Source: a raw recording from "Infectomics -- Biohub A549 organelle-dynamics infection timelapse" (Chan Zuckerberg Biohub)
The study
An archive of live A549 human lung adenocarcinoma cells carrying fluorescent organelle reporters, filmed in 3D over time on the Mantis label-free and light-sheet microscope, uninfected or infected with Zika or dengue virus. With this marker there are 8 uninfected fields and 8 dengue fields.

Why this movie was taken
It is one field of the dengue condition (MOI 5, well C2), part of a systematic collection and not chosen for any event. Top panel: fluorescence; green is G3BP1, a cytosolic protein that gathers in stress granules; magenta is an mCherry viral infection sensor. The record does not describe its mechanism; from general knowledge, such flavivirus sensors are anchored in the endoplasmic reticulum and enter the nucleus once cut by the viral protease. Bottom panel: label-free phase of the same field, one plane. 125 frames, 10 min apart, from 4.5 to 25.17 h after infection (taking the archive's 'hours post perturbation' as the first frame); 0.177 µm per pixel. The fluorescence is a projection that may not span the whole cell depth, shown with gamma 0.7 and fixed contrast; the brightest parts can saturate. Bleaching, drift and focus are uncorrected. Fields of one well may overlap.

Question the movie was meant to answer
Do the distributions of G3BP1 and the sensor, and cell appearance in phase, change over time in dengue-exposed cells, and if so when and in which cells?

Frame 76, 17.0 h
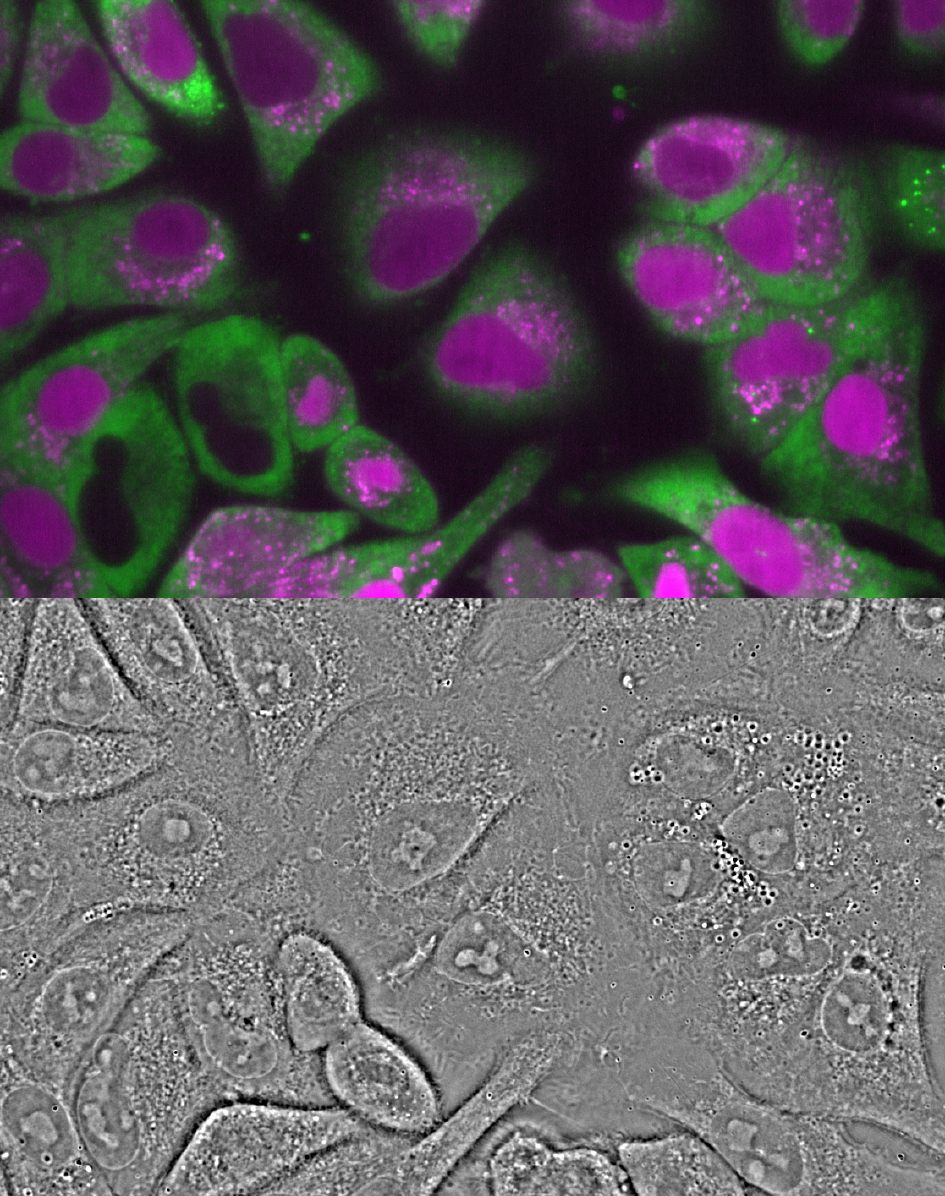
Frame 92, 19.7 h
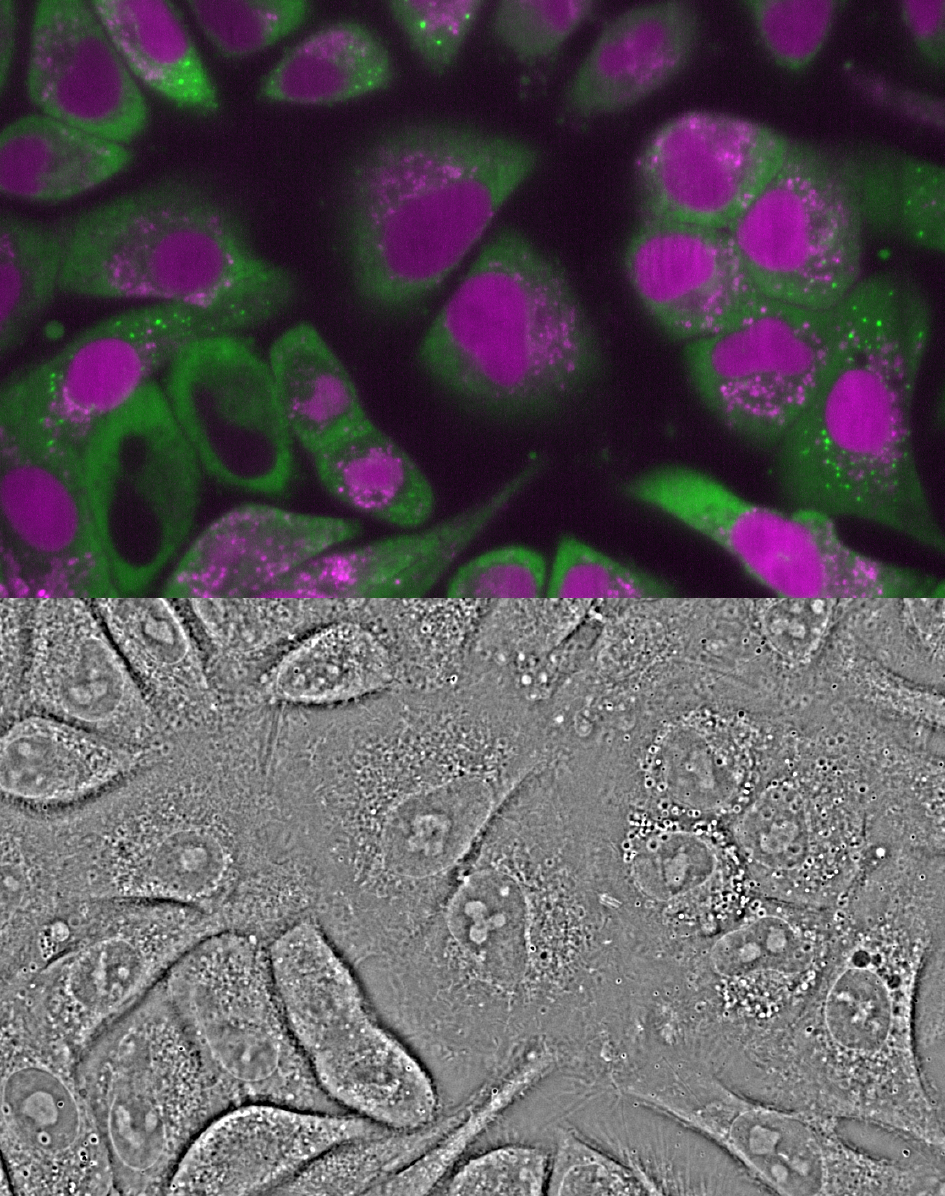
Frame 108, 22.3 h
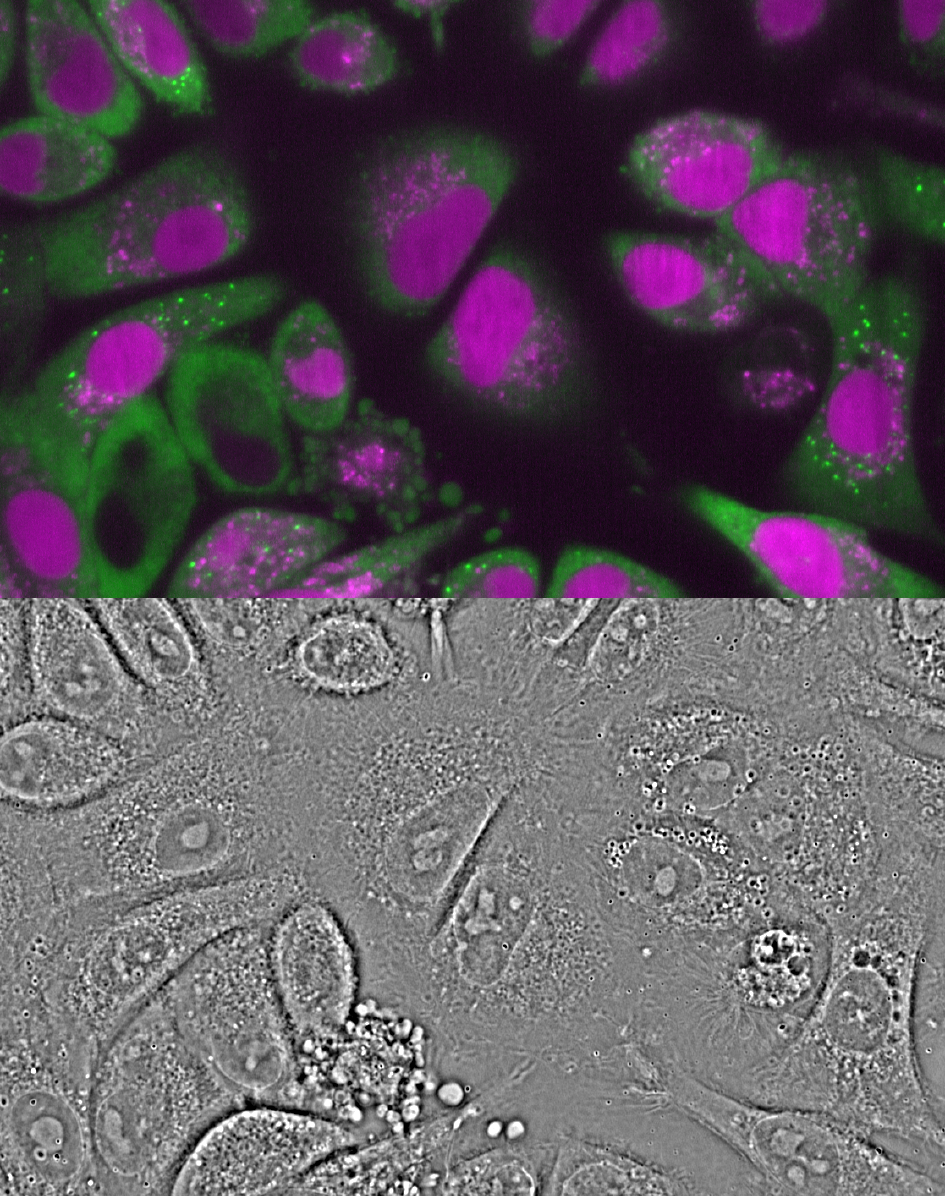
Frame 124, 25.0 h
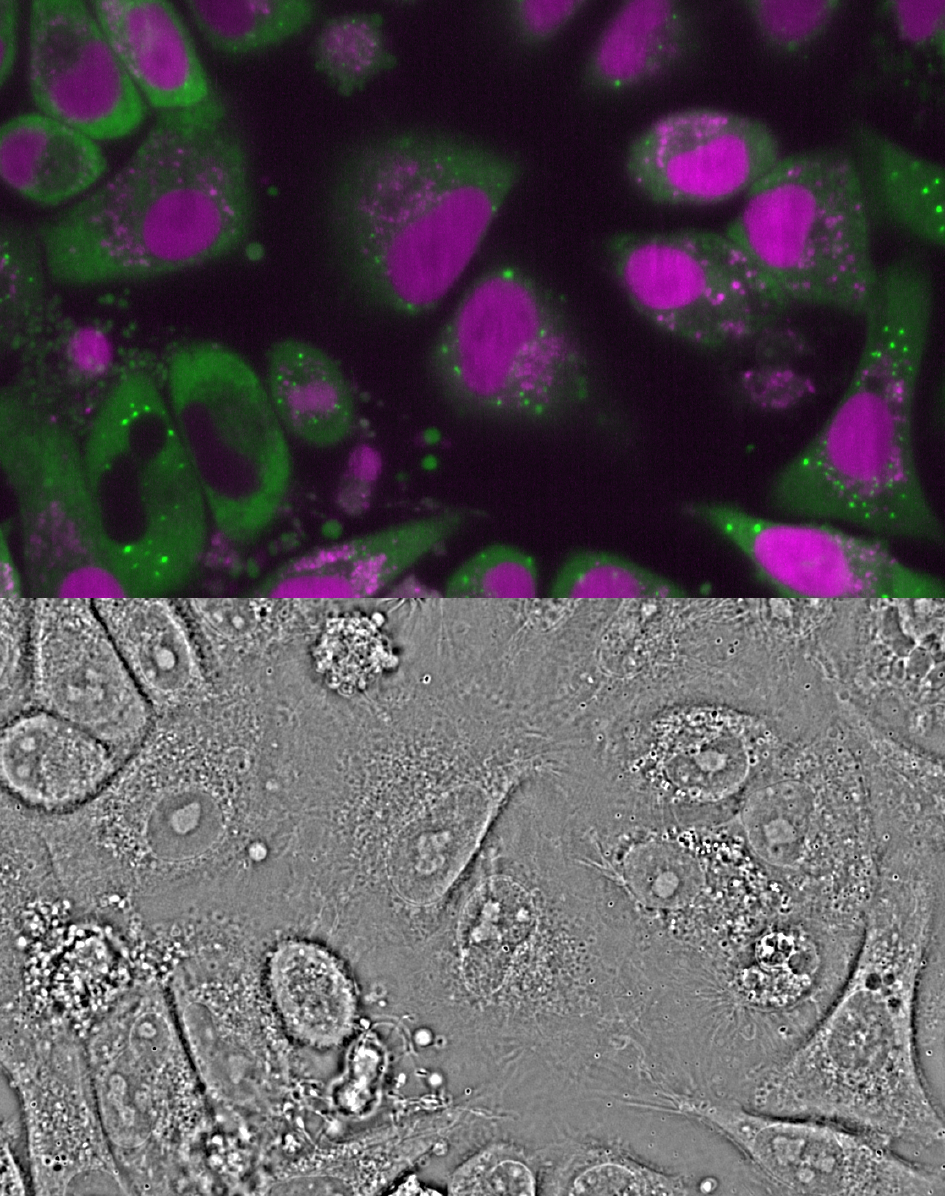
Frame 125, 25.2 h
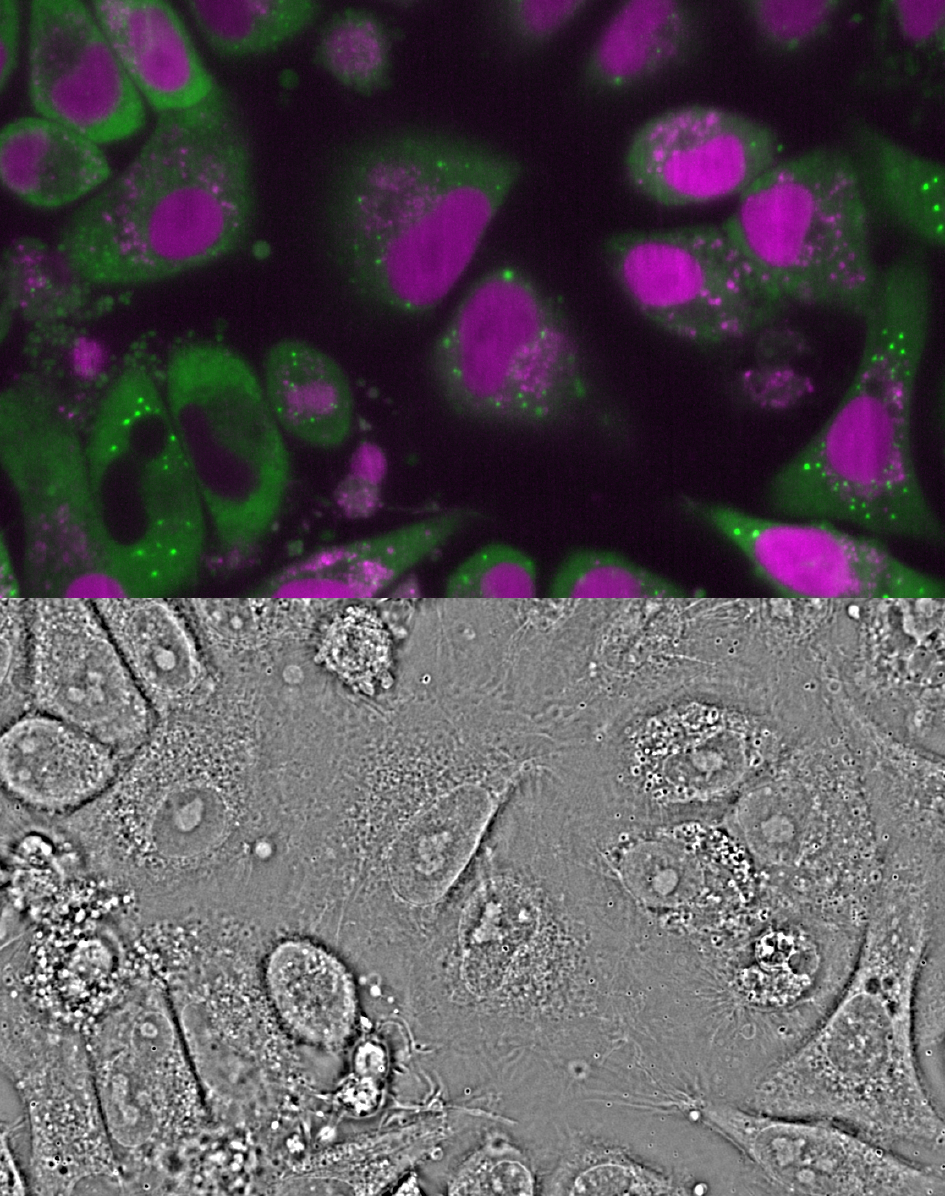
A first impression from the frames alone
One sensor-poor cell forms bright G3BP1 granules as its neighbour collapses, while its abutting partner stays diffuse. Seen: one sensor-poor cell has diffuse G3BP1 until about 23.7 h. It then shows several bright spots in the same 10 min interval in which the adjoining broad cell blebs, and keeps them to 25.2 h. Its partner shares the environment and a long border but stays diffuse. Known: infected cells can release signals that induce G3BP1 granules in bystanders, as in calicivirus infection. Inference: a signal from the dying cell may have acted on the more exposed partner, or this cell was infected but could not be scored because it has almost no sensor. A coincidence is possible with one event.

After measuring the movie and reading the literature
Stress granules appear as neighbouring cell dies; link unproven
In a dengue-exposed culture, one cell suddenly formed stress-granule-like spots in the same 10 minutes that its neighbour burst into blebs, but other cells, including an uninfected one, formed similar spots without visibly touching a dying cell, so the timing may be chance.

The test that would decide this, comparing granule onsets in cells touching a death with matched cells, was not run. What follows is one event and a by-eye sample.

Two adjoining sensor-poor cells sit at the lower left of this dengue field. The left one keeps its G3BP1 smooth until 23.5 h. In the next frame, 23.67 h, it holds about fifteen foci, nine of them bright, while its total green signal hardly changes. The foci coarsen and last to the end; the partner shows none. In that same interval the broad, sensor-positive cell above collapses into blebs. Focus, exposure and bleed-through do not explain it. The projection could hide granules at other depths, which I judge unlikely to produce the step. Which event came first cannot be resolved.

Does the dying neighbour cause it? A second cell touching both sensor-poor cells had collapsed by frame 113, so the partner was exposed to death too and stayed diffuse. An isolated central cell, touching no dying cell, began forming granules at frames 114-116. Of nine cells whose onset I followed across four fields, two began within 50 min of an abutting collapse, one 70-110 min after nearby deaths, one beside old debris, and five with no adjacent death seen. One of the five was uninfected; the cells nearer a death in that field stayed smooth.

Evidence for a local signal remains. In C_2_001000 a sensor-poor cell is smooth until its abutting neighbour bursts at frame 95-96, and granulates 40-50 min later. Those granules dissolve by frame 110 and return at 120. That resembles the sporadically oscillating granules mentioned for dengue-infected Huh7 cells in PMC5225315, but the debris beside it also swelled at frame 117, so a second outside trigger is possible. Overall 2 of 3 sensor-poor cells abutting a collapse responded within an hour; three is too few.

The most economical inference, about even odds, is an asynchronous cell-level stress response that coincided with a death. Granules are commoner in dengue wells than in two uninfected fields, and in the main movie rise after about 17 h, but they are not confined to dengue, and in well B2 counts were already high by frame 34. A signal from the dying cell stands at roughly one in five. Only the diffuse partner shows a slight nuclear sensor rise; whether it is infected, and the left cell not, is untested.

Bystander G3BP1 granules are already known from calicivirus, through soluble factors (PMC8976915). What would be new is onset tied to a neighbour's collapse, and this movie shows only a coincidence. Counting all sixteen fields, with infection stained independently, would settle it.

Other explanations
1. Local signal from a collapsing neighbour (lysate, viral or double-stranded RNA, ATP), about 20%. For: same 10 min interval, or 20-30 min after the frame-113 death; 40-50 min in C_2_001000; 2 of 3 abutting sensor-poor cells. Against: the partner, exposed to the same deaths, stays diffuse; 5 of 9 followed onsets had no adjacent death; 0 of 2 uninfected deaths (B_3_001000 frames 107-108; B_3_001001 frame 120) induced any in the nearest cells. Those controls are weak: looser contact, no virus, only 5 frames of follow-up in the second. Untested: matched comparison, infection stain, ablation.
2. Mechanical release when the broad neighbour retracts, about 10%. For: simultaneity and loss of a shared border. Against: neighbours of rounding mitotic cells showed no obvious granules (not measured).
3. Shared upstream stress on both cells, such as diffusible signals or culture conditions, about 15%. For: individual onsets at frames 114-118 in the main, C_2_001000 and uninfected B_3_001000 fields (1-4 to 17-23 in the last). Against: no common step in field-wide counts.
4. Projection or depth artefact, about 5%. The projection may not span the cell, so a shape change as the neighbour collapses could bring existing granules into view, and granules in the partner could be out of view. Against: mean green and nuclear outline hardly change, the foci coarsen and persist for 10 frames. Gamma, saturation or red bleed-through would not make the step; red shows no matching puncta.
Partner difference: the partner may be infected with dengue suppressing granules, but it may simply express slightly more sensor; undecided.

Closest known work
Nearest opened: PMC8976915 (passages), feline calicivirus. Some uninfected cells near infected ones have G3BP1 foci, and virus-free supernatant induces 'paracrine granules' (1 h treatment used), smaller and more numerous than arsenite granules and faster to disassemble. Same: G3BP1 foci in presumed bystanders. Differs: other virus; bystanders in fixed images; in the passages read, no link to a neighbour's death. Here the granules are few, large and persistent. Left as new: only a single-cell coincidence in time with an adjacent collapse.
PMC5225315 (opened, passages): dengue and Zika suppress stress granules in infected cells; it cites the group's earlier finding of few, sporadically oscillating granules in dengue-infected Huh7 cells (Ruggieri 2012, PMC3873964, not opened). Same: fits an ordinary oscillating response. Differs: no neighbour death.
PMC8347418 (not opened; abstract only): stress granules proposed in radiation bystander effects through conditioned medium.
PMC7307175 (not opened; abstract only): RNA cleavage products induce PKR-dependent antiviral granules.

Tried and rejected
Artefact checks: focus, field intensity and repeated frames, red bleed-through. A synchronous field-wide step at frame 116 was sought and not found, although a few individual cells in three fields switch at 114-118. Not run: a death-triggered statistic with matched cells (deaths and onsets were found by eye on sampled frames; no calls remain), any test of infection or granule composition, and any look at the raw 3D stack. The spot counter includes residual sensor puncta, debris and noise, hence nonzero counts in controls. A check returned nothing and was replaced by a check.

